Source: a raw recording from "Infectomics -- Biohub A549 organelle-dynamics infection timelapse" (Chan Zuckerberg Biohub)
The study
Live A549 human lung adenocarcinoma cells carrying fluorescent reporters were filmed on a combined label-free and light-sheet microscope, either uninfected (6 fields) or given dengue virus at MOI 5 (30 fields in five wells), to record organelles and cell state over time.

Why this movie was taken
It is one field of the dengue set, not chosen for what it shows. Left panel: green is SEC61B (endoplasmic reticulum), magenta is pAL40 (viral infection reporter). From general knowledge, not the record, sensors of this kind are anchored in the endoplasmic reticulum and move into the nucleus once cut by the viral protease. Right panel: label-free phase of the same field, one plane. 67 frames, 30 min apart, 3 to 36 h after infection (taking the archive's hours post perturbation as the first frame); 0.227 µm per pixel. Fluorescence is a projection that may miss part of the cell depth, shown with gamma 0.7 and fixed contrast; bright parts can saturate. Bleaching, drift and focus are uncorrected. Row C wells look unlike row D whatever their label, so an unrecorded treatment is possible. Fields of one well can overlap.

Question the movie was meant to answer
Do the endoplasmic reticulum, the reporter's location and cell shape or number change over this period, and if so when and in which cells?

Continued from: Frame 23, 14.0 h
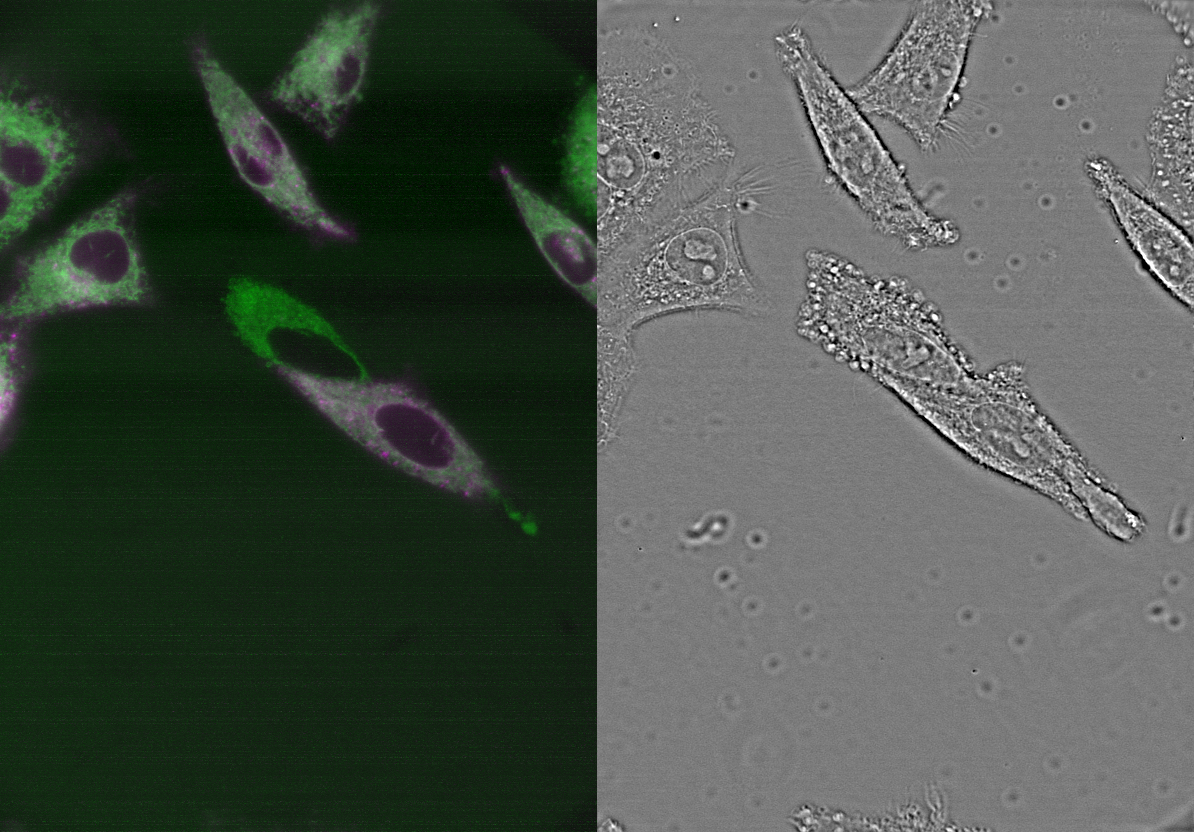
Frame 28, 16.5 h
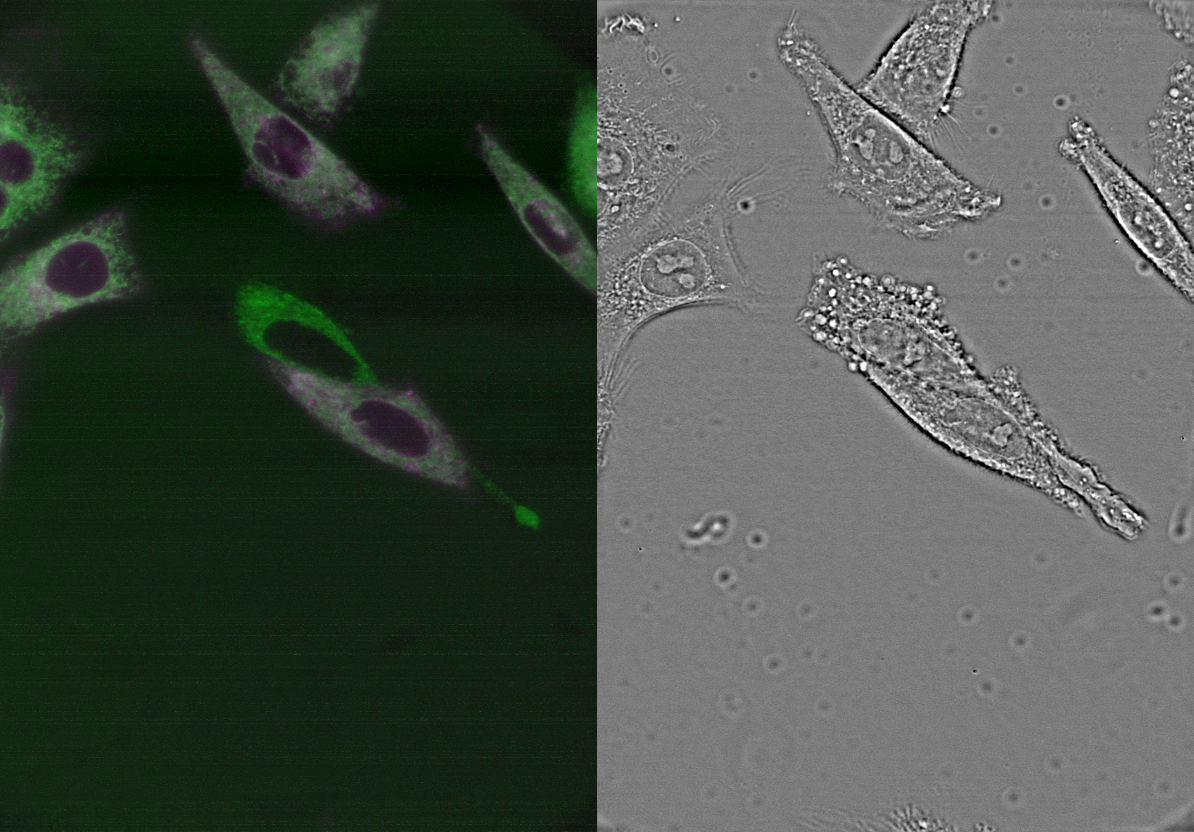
The left daughter is switching from a narrow, tip-led spindle to a broader, flatter cell. Its pAL40-containing, SEC61B-poor tip swells into a bulb by 14.5–15.0 h, then is resorbed as a ragged lamella opens along its flank at 15.5–16.0 h, and a lacy ER network follows. Its nucleus widens while the fold persists, consistent with flattening. Mottled pAL40 over the nucleus is slightly more evident at 16.0–16.5 h, but overlying cytoplasm could explain it, so cleavage remains unproven. ER again partly hides the right daughter's nucleus.

The upper-right cell draws back from its neighbour's far process, moving its pAL40-dim nucleus with it. This exposes a thin SEC61B strand leading to the far bead, so the spindle-shaped cell probably kept an ER connection there while the bead shrank and regrew. Its broad end instead loses ER from the margin, where rounded blebs become more prominent, suggesting local cortical contraction or stress; infection cannot be inferred without usable pAL40.

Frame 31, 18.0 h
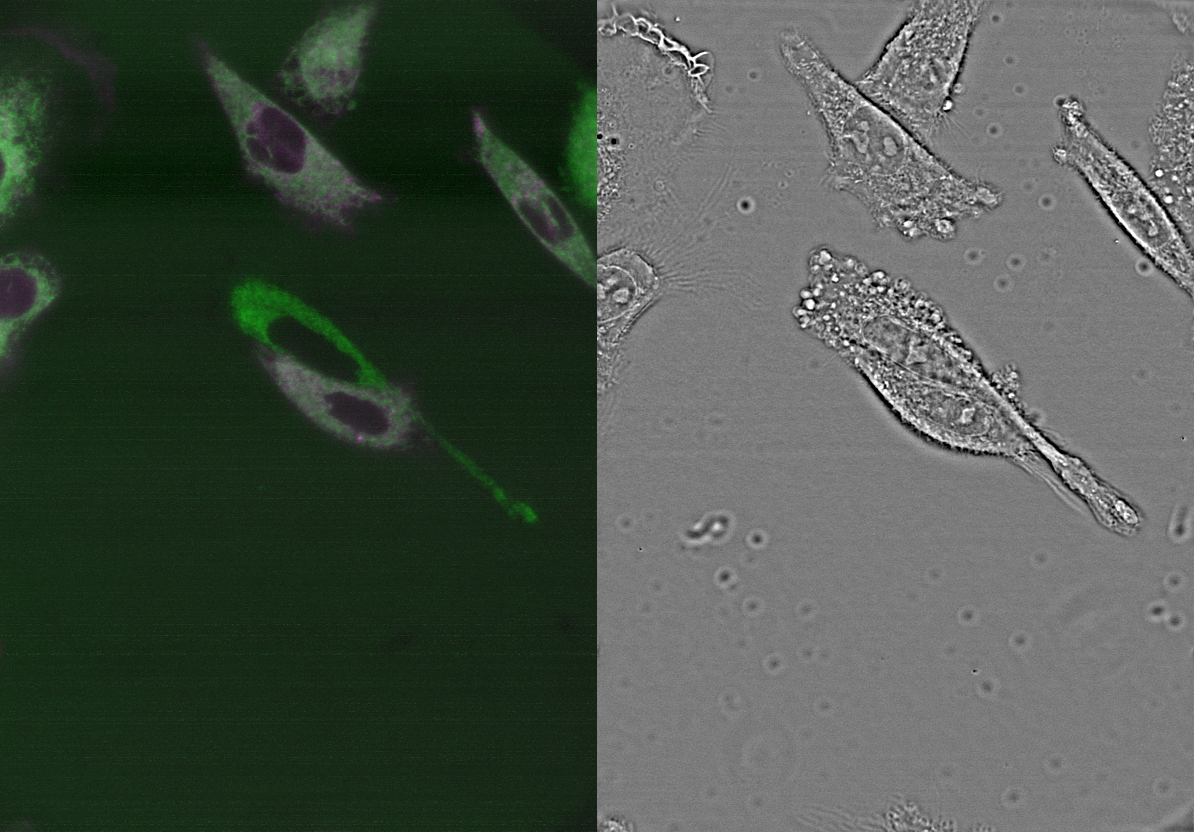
The migrating cells are pulling back, still with no reporter sign of viral protease. The small cell beside the binucleate cell draws its body and nucleus out of its broad lamella, slowly at first and fastest after 17.0 h, leaving a brush of retraction fibres. Next to it, a thick ruffle rich in pAL40 but poor in SEC61B builds by 17.5 h and has spread outward into an arc by 18.0 h. It probably belongs to the binucleate cell, where actin would be folding up membrane ahead of the ER.

The upper-right cell keeps withdrawing from its neighbour's far process, and its nucleus shortens. This uncovers a continuous SEC61B strand to the far bead, confirming the ER link suspected at 16.5 h. By 18.0 h ER is more evenly spread along it. The spindle-shaped cell's broad end keeps blebbing; small SEC61B specks enter the margin at 17.5 h, then vanish.

The left daughter's mottled nuclear pAL40 has not risen further, which weakens any cleavage reading.

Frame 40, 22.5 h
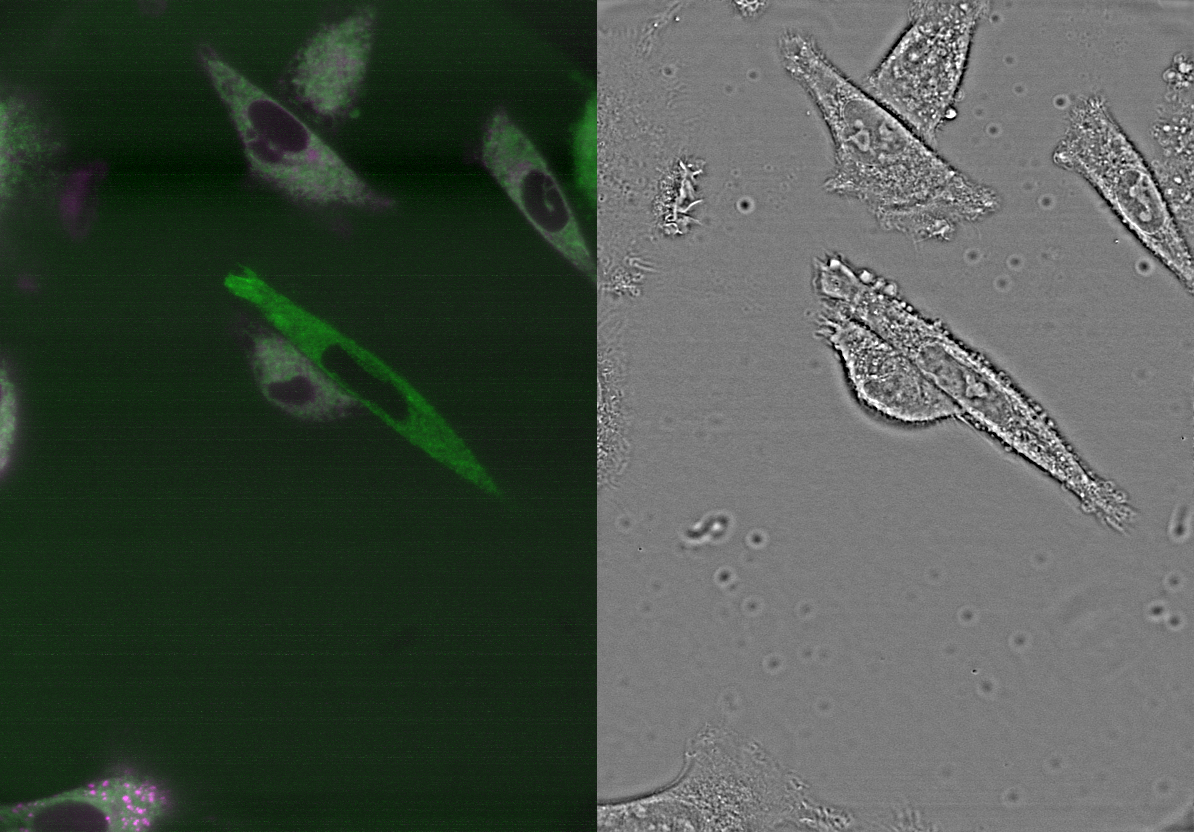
The spindle-shaped cell has moved its body into the long process it already had. ER begins flooding along the thin strand by 18.5 h and by 19.0 h has made it a wide, SEC61B-filled arm, nearly doubling the cell's visible ER area from about 235 to 460 µm² in an hour. The nucleus then shifted that way more gradually while the far tip barely advanced, as if microtubules and actomyosin were carrying contents into an anchored process. The withdrawing neighbour may also have freed space. The opposite end has lost most of its blebs and narrowed, mainly after 21.0 h, which weakens my 16.5 h stress reading.

The neighbour draws back and compacts, and its exposed nuclear area shrinks. The right-edge cell instead flattens, and its nucleus opens into a broad oval with a curved SEC61B fold.

The pAL40-rich, ER-poor ruffle beside the binucleate cell collapses at 20.0 h, returns as a long ridge at 20.5 h, fades at 21.0 h and re-forms by 22.0 h, fitting membrane folding that cycles within one to two hours. A cell entering from below carries many bright pAL40 puncta, perhaps endolysosomal, yet its nucleus is dim. No visible nucleus shows convincing reporter cleavage.

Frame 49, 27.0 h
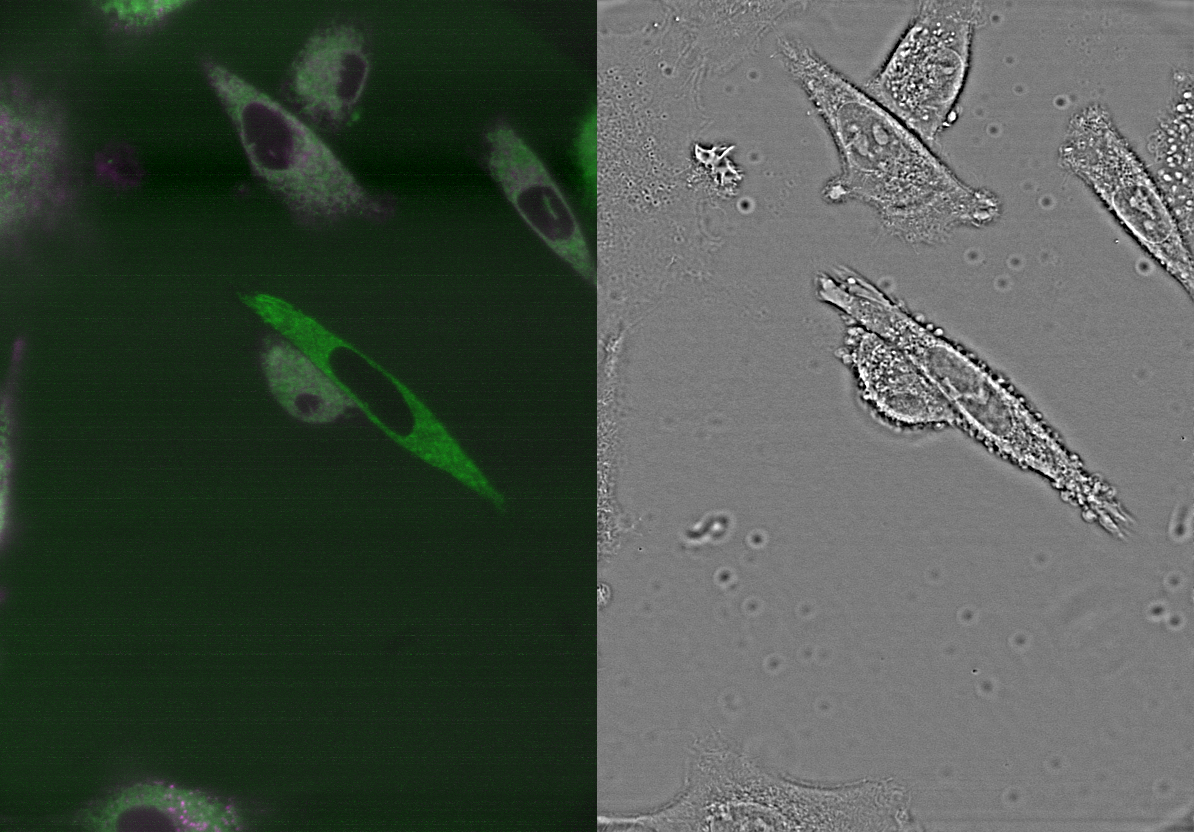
The spindle-shaped cell has largely finished moving its contents, and its nucleus is now relaxing: the ER-free area widens into a broad oval while both cell ends barely advance and the ER at the upper end tapers. Nuclear flattening or growth would fit. The neighbour on its flank does the reverse, its exposed nucleus shrinking to a small spot as its margin blebs more; thickening with overlying ER is likelier than nuclear loss, though stress is possible.

The cell with the folded nucleus, probably the left daughter, has opened its lobes into a nearly smooth oval by 25.0–25.5 h, leaving short SEC61B streaks. The nucleus of the cell behind it emerges from 23.5 h. The bottom-edge cell brings its nucleus forward while its pAL40 puncta become fewer and dimmer, through dispersal, turnover or leaving the imaged depth. A cell bright in both markers dips in from the top edge, most fully around 24.0–24.5 h. The pAL40-rich ruffle keeps cycling, absent from 23.5 to 25.0 h and returning by 25.5–26.0 h.

Visible nuclei remain pAL40-dim, so 27 h still brings no convincing evidence of viral protease.

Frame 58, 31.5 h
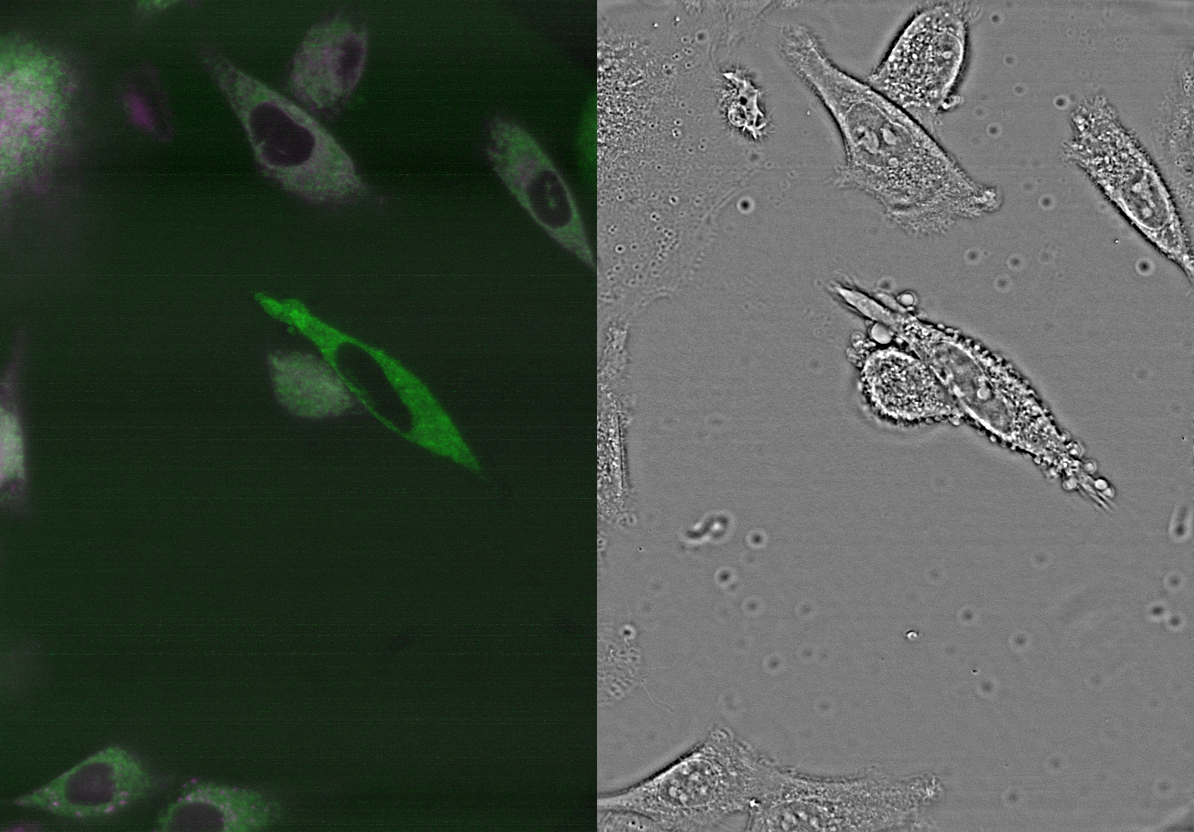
The bottom-edge cell has divided, despite the dengue inoculum. It is broad, with a clear nucleus, until 28.5 h. By 29.0 h it has drawn into a polygon whose ER shows only irregular gaps, and at 29.5 h it is a rounded body with radiating retraction fibres and an ER-free core lacking a SEC61B rim, as in the 5.5 h mitosis. At 30.0 h two compact cells are joined by an intercellular bridge, still present at 30.5 h and no longer clear by 31.0 h. Both respread by 31.5 h, each with a pAL40-dim nucleus and bright puncta. A left-edge cell also contracts at 30.0 h, blebs violently at 30.5 h and respreads by 31.5 h; a third dividing cell would fit, but too little of it is in view.

The spindle-shaped cell is retracting at both ends: its ER tapers and larger blebs swell there, mainly from 30.0 h. Its rounded neighbour lost its last exposed nuclear spot by 28.0 h and stays compact. Both suggest contraction with weakened cortex-membrane attachment, perhaps stress, but do not identify infection as the cause.

In the probable left daughter, a mottled pAL40 patch over the nucleus at 28.0 h clears by 30.0 h, fitting overlying cytoplasm rather than cleaved reporter accumulating. The pAL40-rich ruffle still cycles, and visible nuclei stay dim.

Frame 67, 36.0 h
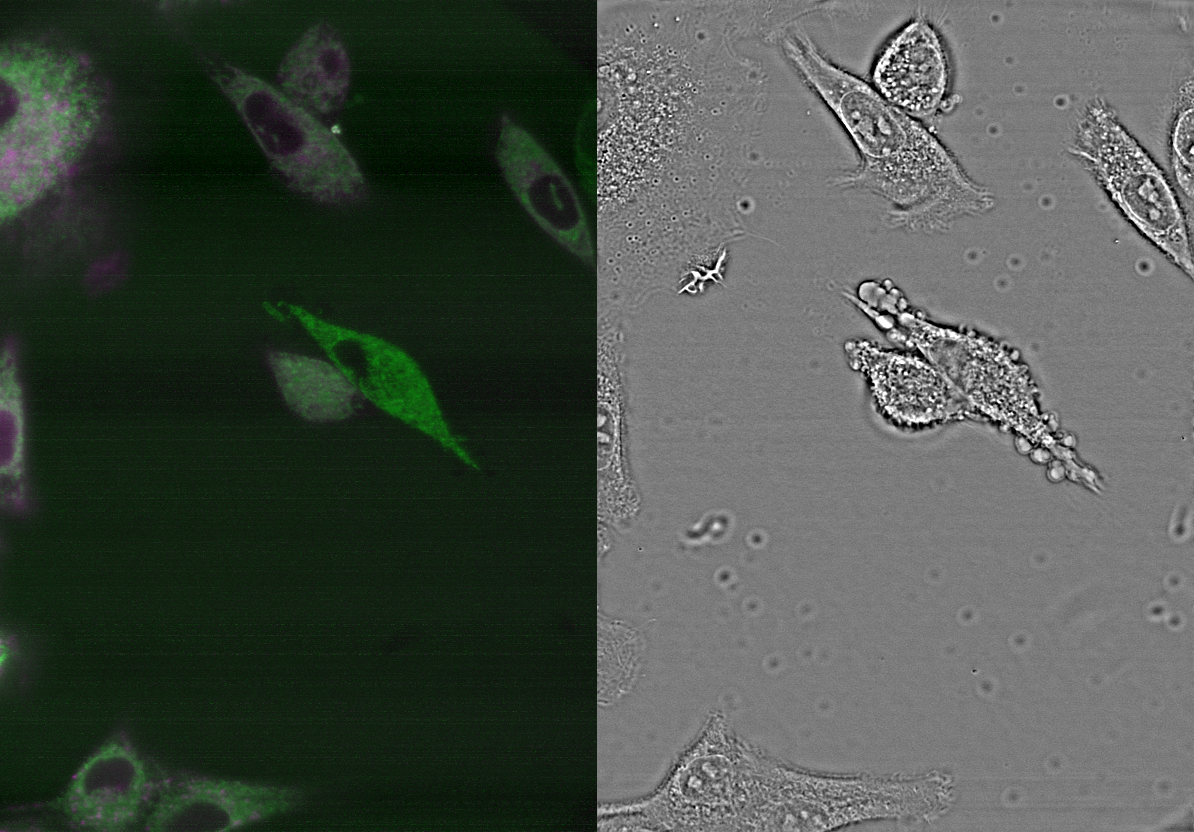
The spindle-shaped cell is contracting into a thicker body. Its exposed nucleus shrinks steadily from a long oval of about 155 µm² to a small, irregular gap near the upper end, while the middle bulges and ER tapers into the lower tip. Phase shows the swollen body, so overlying ER is likelier than nuclear loss. From 32.5 h its upper ER frays, leaving a separate strand by 33.5 h, and blebs cluster at both ends. This sustained change strengthens the stress reading, but similar blebbing and compaction occur in uninfected wells of this experiment, and the cell stays attached, so neither infection nor death is shown. Its compact neighbour does not recover.

In the probable left daughter, pAL40 covers the nucleus at 33.0 h together with some SEC61B and clears by 34.0 h, again fitting overlying cytoplasm. The ruffle collapses after 31.5 h and re-forms at 33.5 h and again at 36.0 h. The bottom pair stays spread, with two nuclei.

The left-edge cell's nucleus comes into view from about 32.5–33.0 h. Its pAL40 is brighter than elsewhere but holds near 0.7–0.8 of its own cytoplasm, as uninfected nuclei can, so it looks like baseline in a strongly expressing cell. No tracked nucleus gains pAL40 lastingly by 36 h. Absent, blocked or late infection could explain that; a generally unresponsive reporter is unlikely, because in another dengue well nuclei outshine their cytoplasm by 9 h.

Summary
These A549 cells migrate by pushing out a front, moving ER and nucleus into it, and releasing the rear. In a related sensor, dengue protease at the ER frees the reporter to enter the nucleus from about 8 h [PMC9640912]. Here, motility and division explain most changes. The elongated cell rounded at 5.5 h, became two daughters by 6.0 h, and these separated after 7.0 h, probably by abscission. The right-edge cell rounded at 10.5 h and probably divided by 12.0 h, and the bottom-edge cell divided between 29.5 and 30 h. The upper-right cell joined the spindle-shaped cell at 5.0 h, recoiled its rear between 6 and 9 h, and re-flattened by about 12 h. The spindle-shaped cell kept a thin ER strand in its far process, refilled it by 19 h, and moved its nucleus after it. Later, the upper-right cell compacted (by 28 h), and the spindle-shaped cell contracted and blebbed (from about 30 h), suggesting stress. Tracked nuclei never gained pAL40 lastingly.

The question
Largely answered for this field. Cell shape and ER distribution change throughout, in nearly every cell: compare 3.0, 5.5, 9.0 and 16.5 h. No distinct dengue-like ER rearrangement is resolved. Number rises by two clear divisions (5.5–6.0 and 29.5–30 h) and one probable one at the right edge (10.5–12.0 h); a left-edge cell may also have divided at 30–31 h. Other changes come from cells crossing the field edges, and no death is shown. The reporter does not relocate lastingly: clear nuclei stay dimmer than their own cytoplasm, and the left daughter's nuclear signal falls from about 0.4 of cytoplasm at 7 h to 0.2 at 36 h. The brighter left-edge nucleus holds steady at 0.7–0.8, within the range of uninfected cells. By contrast, in dengue well D3 nuclei begin loading by about 6–8 h and reach three to nine times the cytoplasm by 9–27 h. Dengue-labelled C3 in row C, like this well, shows no such change, so infection here was absent, blocked or too weak to report; an unrecorded row C treatment could be why. The spindle-shaped cell lacks usable pAL40, overlying ER hides some nuclei, and general dimming, possibly bleaching and also seen in uninfected wells, could mask small gains. Blebbing and compaction occur in uninfected wells too, so they do not indicate dengue.

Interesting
1. The spindle-shaped cell's far ER lump comes and goes (nearly gone at 13.0 h), then sits as a bead on a thread (16.5 h), before ER refills the process in about an hour (18–19 h) and the nucleus follows (to 22.5 h). A retained strand may guide refilling. The sequence is clear, the mechanism a guess. Photobleach the arm, and compare nocodazole with myosin inhibition.

2. Nuclei fold or crumple as cells retract and reopen as they spread: the upper-right cell at 7.0 and 12.0 h, the probable left daughter by 25.5 h. Released tension may leave excess envelope. I am moderately confident, because overlying ER can mimic folds. Image lamin and DNA in 3D while cells stretch and relax on an elastic substrate.

3. Fronts and ruffles hold pAL40 but little SEC61B, from the first hours and most strikingly in the cycling ruffle beside the binucleate cell after 17.5 h. Uninfected cells show the same margins, so this is not a sign of infection. Some reporter may be cytosolic or on other membranes, which could also explain the nuclear baseline. The mismatch is clear, its cause uncertain. Co-image plasma-membrane and cytosolic markers, and compare uncleavable pAL40.

